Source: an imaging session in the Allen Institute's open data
# A motor cortex neuron that fires as licking starts speeds each trial and delays the next

In this session one neuron in a mouse's motor cortex controlled a water spout. When the neuron was active, the spout moved toward the mouth. The mouse was rewarded on all 75 trials, typically about a second after the trial began, yet it spent 84% of the 36 minutes waiting.

Both facts owe much to a threshold set so low that the neuron's resting signal often crossed it. The neuron's own habits added to both. At the start of a trial its burst brought the spout in quickly. Between trials the rig required the neuron to fall quiet, but the mouse kept dabbing at the empty spout, and nearly every dab came with another burst. The long waits held more than 800 of these isolated licks, and they show that nearby cells treat starting to lick and continuing to drink as different things.

## The circuit and the task

The recording follows 22 hand-picked cells in the primary motor cortex of a five-month-old female mouse. They lay 125 micrometres deep, in upper layer 2/3, and were imaged about 19 times a second. The mouse carried the red calcium indicator jRGECO1a under the Thy1 promoter (PLoS One, 2018; PMC6181368), so the cells are presumably excitatory neurons. It had also been prepared for work on noradrenaline neurons, but nothing here measures that system. Activity is given as a percentage of each cell's resting fluorescence.

Each trial began with the spout withdrawing, followed 0.19 seconds later by a tone. The chosen cell, called the conditioned neuron, then had ten seconds to bring the spout 7 millimetres back. The brighter the cell, the faster the spout moved, and a lick on arrival released water. After two seconds for drinking, the wait began. The spout stayed at the mouth, and the wait ended only when the neuron had stayed near or below its threshold for half a second. The next trial followed about 1.4 seconds later. The threshold lay at about the cell's resting brightness, and the signal exceeded it 71% of the time.

In published work on this task, conditioned neurons are chosen for responding weakly at trial start. Their activity then roughly doubles over 40 trials while most neighbours change little (bioRxiv preprint, 2026; PMC12991118). This neuron was a different kind of cell, and the session took a different course.

## What the cells did

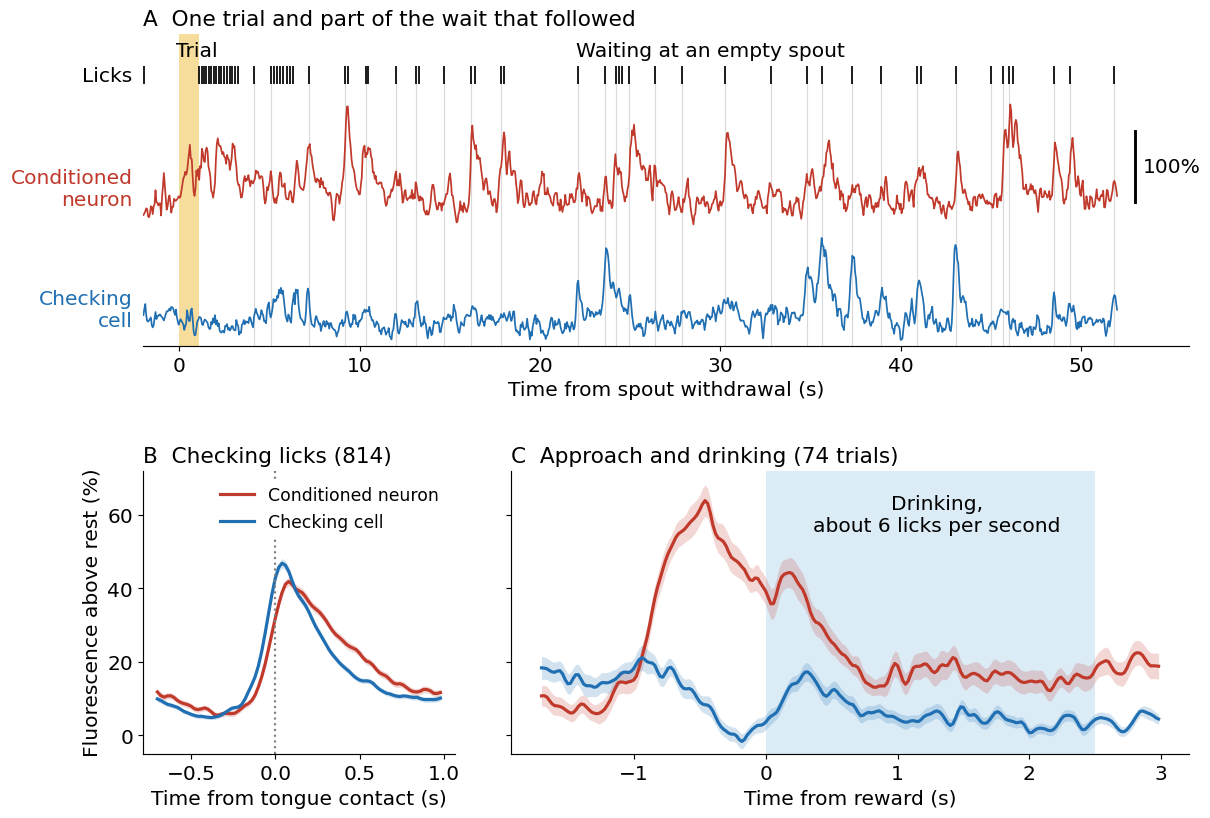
### 1. The conditioned neuron marks the start of licking

During waits the mouse typically touched the spout every 1.4 seconds, and 92% of these visits consisted of only one or two licks. I call the isolated ones checking licks. Panel A above shows them punctuating the neuron's activity.

Across 814 checking licks the conditioned neuron rose by an average of 35% at its peak (panel B; shading shows standard errors). It rose on nine licks in ten. The rise began more than a tenth of a second before the tongue touched the spout and was half complete about 40 milliseconds before, so contact cannot have been the trigger. The link also held in the other direction. Of the neuron's 401 large bursts during waits, 89% peaked within a few tenths of a second of a lick, against 44% of randomly chosen moments.

A cell that simply followed the tongue should be most active during drinking, when the mouse licked six times a second. This one subsided (panel C). One to two seconds after reward it stood 17% above rest. That was more than the 7% of lick-free pauses, but no higher than its average through the waits, although the mouse was licking five times as fast. Water was not needed for the decline. In 20 long unrewarded bouts, the neuron fell from 57% at the first lick to 22% at the last.

Seven of the 22 cells showed a rise of at least 5% that outlasted a checking lick, so the conditioned neuron was one of the two strongest members of a sizeable minority. Other work has shown that the tongue-and-jaw region of motor cortex encodes lick direction and is needed for licking to the opposite side (Neuron, 2019; PMC6859494), though this field is not known to lie in that region. A plausible reading is that these cells take part in launching a movement toward the spout, and that brainstem rhythm circuits then sustain drinking with less help from them. The cells could equally follow the jaw, or a change of posture that accompanies the first lick.

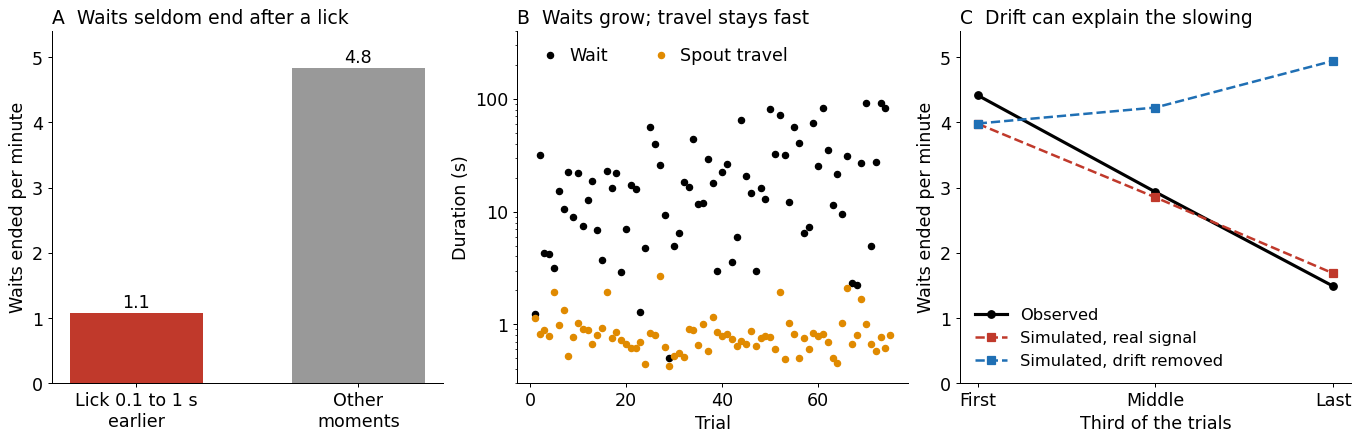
### 2. Checking licks and a low threshold hold up the next trial, and slow brightening makes it worse

The median wait lasted 16 seconds and the longest completed one 92 seconds. Waits ended at a rate of 1.1 per minute when the mouse had licked 0.1 to 1 second earlier, a window that allows for the rig's lag, and 4.8 per minute otherwise (panel A). Only 21 of the 74 completed waits ended just after a lick, where chance predicts 53 (95% range, 46 to 60). The mechanism is probably direct. Each lick comes with a calcium transient that takes about a third of a second to fall by half, and the next lick often arrives before the cell has been quiet for long enough.

Licks account for only about half of the waiting, however. Even in lick-free pauses the noisy signal exceeded the threshold 59% of the time. At the lick-free rate, waits would still have averaged about 12 seconds, against the observed mean of 25.

The mouse did not escape this trap. The neuron's response to a checking lick was the same in each third of the trials, and visits to the spout slowed only from 0.69 to 0.59 per second. Meanwhile the median wait grew from 10 to 16 to 29 seconds (panel B), and rewards fell from 3.3 to 1.4 per minute.

That decline could be mistaken for fatigue, or for a neuron made more excitable by conditioning. A duller cause is enough. All 22 cells slowly brightened, by a median of 13% between the first and last thirds. The conditioned neuron brightened least, by 5%, but with the threshold sitting at its resting level even that mattered. An approximate simulation of the rig, fed the real signal, reproduced most of the slowing. With the slow brightening removed, the slowing disappeared (panel C). Licking therefore helps explain when a wait could end, while a field-wide drift, probably optical, is enough to explain why waits lengthened.

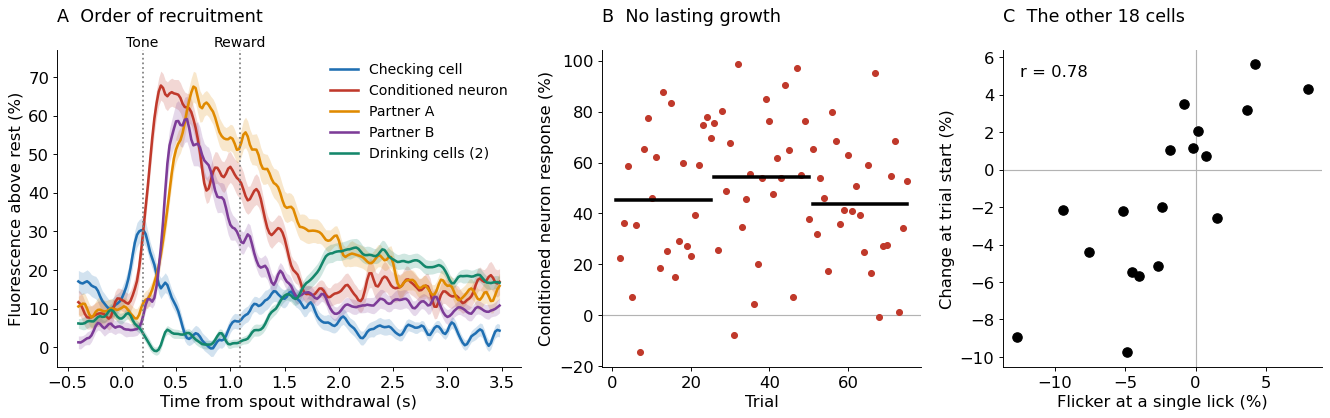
### 3. The burst that brings the spout in was there from the beginning

Withdrawal of the spout set off a rapid succession (panel A). First came the other strong lick neuron, which I call the checking cell. It reached half its peak after 0.09 seconds, before the tone had sounded. The conditioned neuron followed at 0.23 seconds. Two further cells, its partners, followed at 0.38 and 0.44 seconds. The conditioned neuron and both partners each rose by nearly 60% at their peaks, and each rose on at least 71 of the 74 fully imaged trials. The tongue first touched the returning spout at about 0.97 seconds. This order need not be a chain of connections, since the cells could receive inputs with different delays.

The burst brought the spout home in a median of 0.78 seconds. The perfect hit rate itself says little: activity taken from random moments in the waits would also have succeeded essentially every time, in about two seconds. Even the signal from lick-free pauses would have done so, in about three and a half. What the burst contributed was speed.

It showed no lasting growth. Averaged over the approach, the response was 45%, 54% and 44% in successive thirds of the trials, with no trend (panel B). It was also present in a run of five trials a few minutes earlier, in which no lick was registered and no water given. One result points toward slight early improvement: travel took a median of 0.94 seconds in the first ten trials and 0.76 seconds afterwards (p = 0.03, for a split chosen after seeing the data).

The simplest explanation is that the mouse already reacted to the departing spout with a movement, and the chosen neuron happened to be part of that reaction, though a sensory response to the spout's motion could look similar. With success guaranteed, there was little pressure to change. Whether earlier days of training built the reaction is unknown.

### 4. The apparent suppression of neighbours may be partly the trace of a mouth movement

As the conditioned neuron rose, six other cells dimmed reliably, by 4 to 10%. This looks like an active ensemble inhibiting its surroundings, but there is good reason to doubt it.

Checking licks came with a flicker across the field, lasting about 0.16 seconds, in which some cells dimmed and others brightened. The flicker is briefer than the cells' calcium transients and recurred weakly with each lick of drinking, so it is most likely caused by tissue shifting as the mouth opens. Among the 18 cells outside the leading four, the size and sign of a cell's flicker predicted its change at trial start (correlation 0.78; panel C).

The flicker pattern appeared about 0.17 seconds after the spout withdrew, long before any tongue contact. My inference is that the mouse was already opening its mouth or licking the air. If so, the burst that speeds a trial and the burst that prolongs a wait accompany much the same act. No video was available to confirm this, and the microscope's coarse motion estimate showed almost no displacement at either moment.

The flicker does not account for everything. Its match to the cells' changes fell from 0.85 early in the approach to 0.47 late in it, while the six cells stayed just as dim. All six then brightened during drinking, when the mouth was busiest. Real inhibition therefore remains possible, especially as the spout nears the mouth.

The conditioned neuron's own signal is hard to explain as tissue movement. It outlasted the flicker, and it was nearly as large on the third of licks with the least flicker as on the third with the most (26% against 33%).

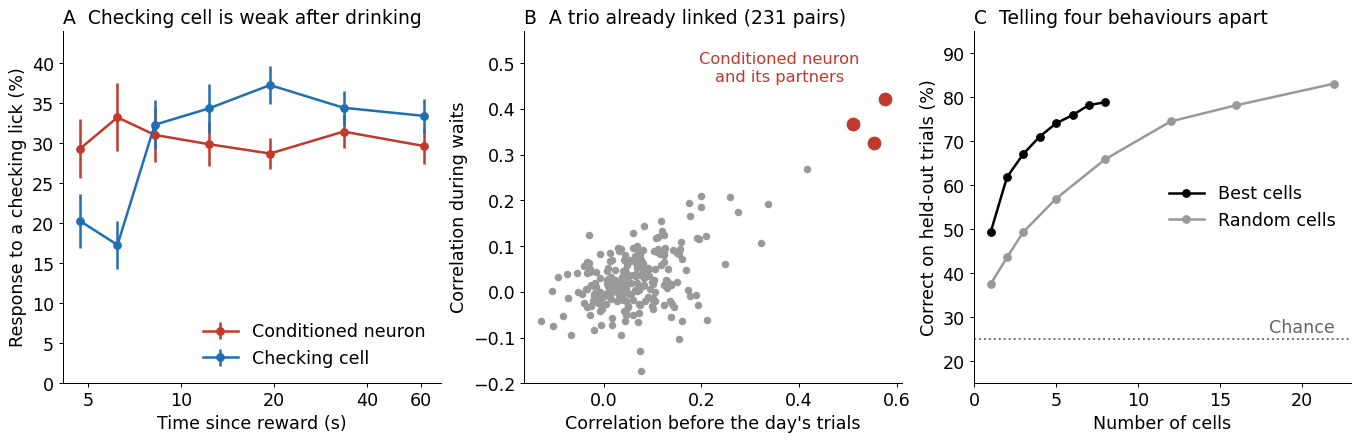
### 5. The checking cell is muted for several seconds after a bout of licking

The checking cell was tied to isolated licks even more tightly than the conditioned neuron. Of its 335 large bursts during waits, 97% came with a lick. It reached half of its 41% peak rise about 70 milliseconds before contact, within one imaging frame of the conditioned neuron. Yet it was close to rest when the tongue first met the returning spout, and during drinking it averaged only 5% above rest.

It stayed subdued after drinking had ended (panel A). Checking licks made four to seven seconds after a reward raised it by 18% on average. Licks made more than ten seconds after the same reward raised it by 33% (44 waits, p < 0.0001). The difference survived allowing for the pause before the lick. For those same licks the conditioned neuron gave 32% and 31%, so the effect was not a general loss of signal.

Water may not be the cause. Within four seconds of an unrewarded bout, the checking cell's response was also smaller, at 26% against 36% (53 licks, p = 0.008). Once the number of licks in the previous five seconds was allowed for, a recent reward had no clear further effect.

The two cells were also nearly independent from lick to lick: the sizes of their responses correlated at −0.08. They share the timing of a movement, but something different seems to set the strength of each. The checking cell may adapt or receive slow inhibition during repeated licking, or it may prefer a form of lick that is rare just after a bout. These are guesses that the session cannot separate.

### 6. The conditioned neuron belongs to a trio that was linked before the day's trials

Most pairs of cells shared very little. In four minutes of spontaneous activity before the task, when licking was not logged, the median correlation among the 231 pairs was 0.06. The three strongest pairs, at 0.51 to 0.58, were exactly those linking the conditioned neuron and its two partners. The next, at 0.42, tied partner A to a fourth cell, so the group has no sharp edge. Time-shifted traces rarely gave any pair more than 0.31.

The same three pairs led during the waits, at 0.33 to 0.42, after the average effects of licks were discounted (panel B). Allowing for brain motion and for the other cells' mean signal barely weakened the spontaneous correlations, which stayed near 0.5. The three had independent frame-to-frame noise and different response times, so they are unlikely to be one cell recorded three times.

Rewarding one neuron thus meant rewarding an existing group. Photostimulation experiments in this task find that correlated neurons tend to influence each other more strongly, though the relation is weak (PMC12991118). Local excitation could bind this trio, and so could common input related to a movement.

The trio was not a rigid unit. A checking lick drove the conditioned neuron to about 60% of its trial response, partner A to a third and partner B to about a seventh. From trial to trial the three were modestly related: their rises correlated at 0.25 to 0.38, and the levels they reached at only −0.02 to 0.24. The partners may need the stronger or longer drive of pursuing a spout that has moved away.

### 7. Other cells take over during drinking, and a handful report the whole cycle

As the trio faded, three other cells rose 11 to 17% above their waiting levels. Two of them, shown in green in the third figure, reached half their peaks 0.5 and 0.8 seconds after reward. These two stayed flat during 23 unrewarded bouts of five or more licks. The third was also active without water.

The first two might signal water or swallowing, but the evidence is incomplete. Rewarded bouts were more vigorous than dry ones. In the few bouts with similar lick counts, one cell's preference for water shrank, while the other's held or vanished depending on how the bouts were matched. They are best described as cells of sustained drinking.

This division of labour makes the mouse's behaviour readable from few cells (panel C of the last figure). Half a second of activity from all 22 distinguished a pause in licking, a checking lick, the spout's approach and drinking with 82% accuracy on held-out trials, where chance is 25%. Three well-chosen cells gave 66% and six gave 76%, a level that took 12 to 16 random cells to reach. The conditioned neuron alone gave 48%, and leaving it out cost only one point. No single cell was worth more than about five points, so the information was widely shared. Some of this readout probably draws on the movement flicker, since the 16 cells outside the main groups still gave 64%.

## What this session adds

In this one mouse, neighbouring cells in upper motor cortex divided a simple act into parts. One fired with isolated licks and was muted after bouts of licking. A linked trio was most active while the spout was out of reach, and other cells rose once drinking was under way. The cells were few and hand-picked, and their signals include some light from surrounding tissue, so these proportions should not be extended to the cortex at large.

The session also shows what an interface inherits when it is attached to a neuron that already has a role. Raising this cell's activity required nothing new from the mouse. Quieting it meant contending with both a habitual lick and a threshold within the resting noise, and in 36 minutes the mouse made little progress at that. A testable prediction follows: moving the spout out of reach between trials, if it stopped the checking, should roughly halve the waits without any change in the neuron. Removing the rest would probably take a higher threshold.

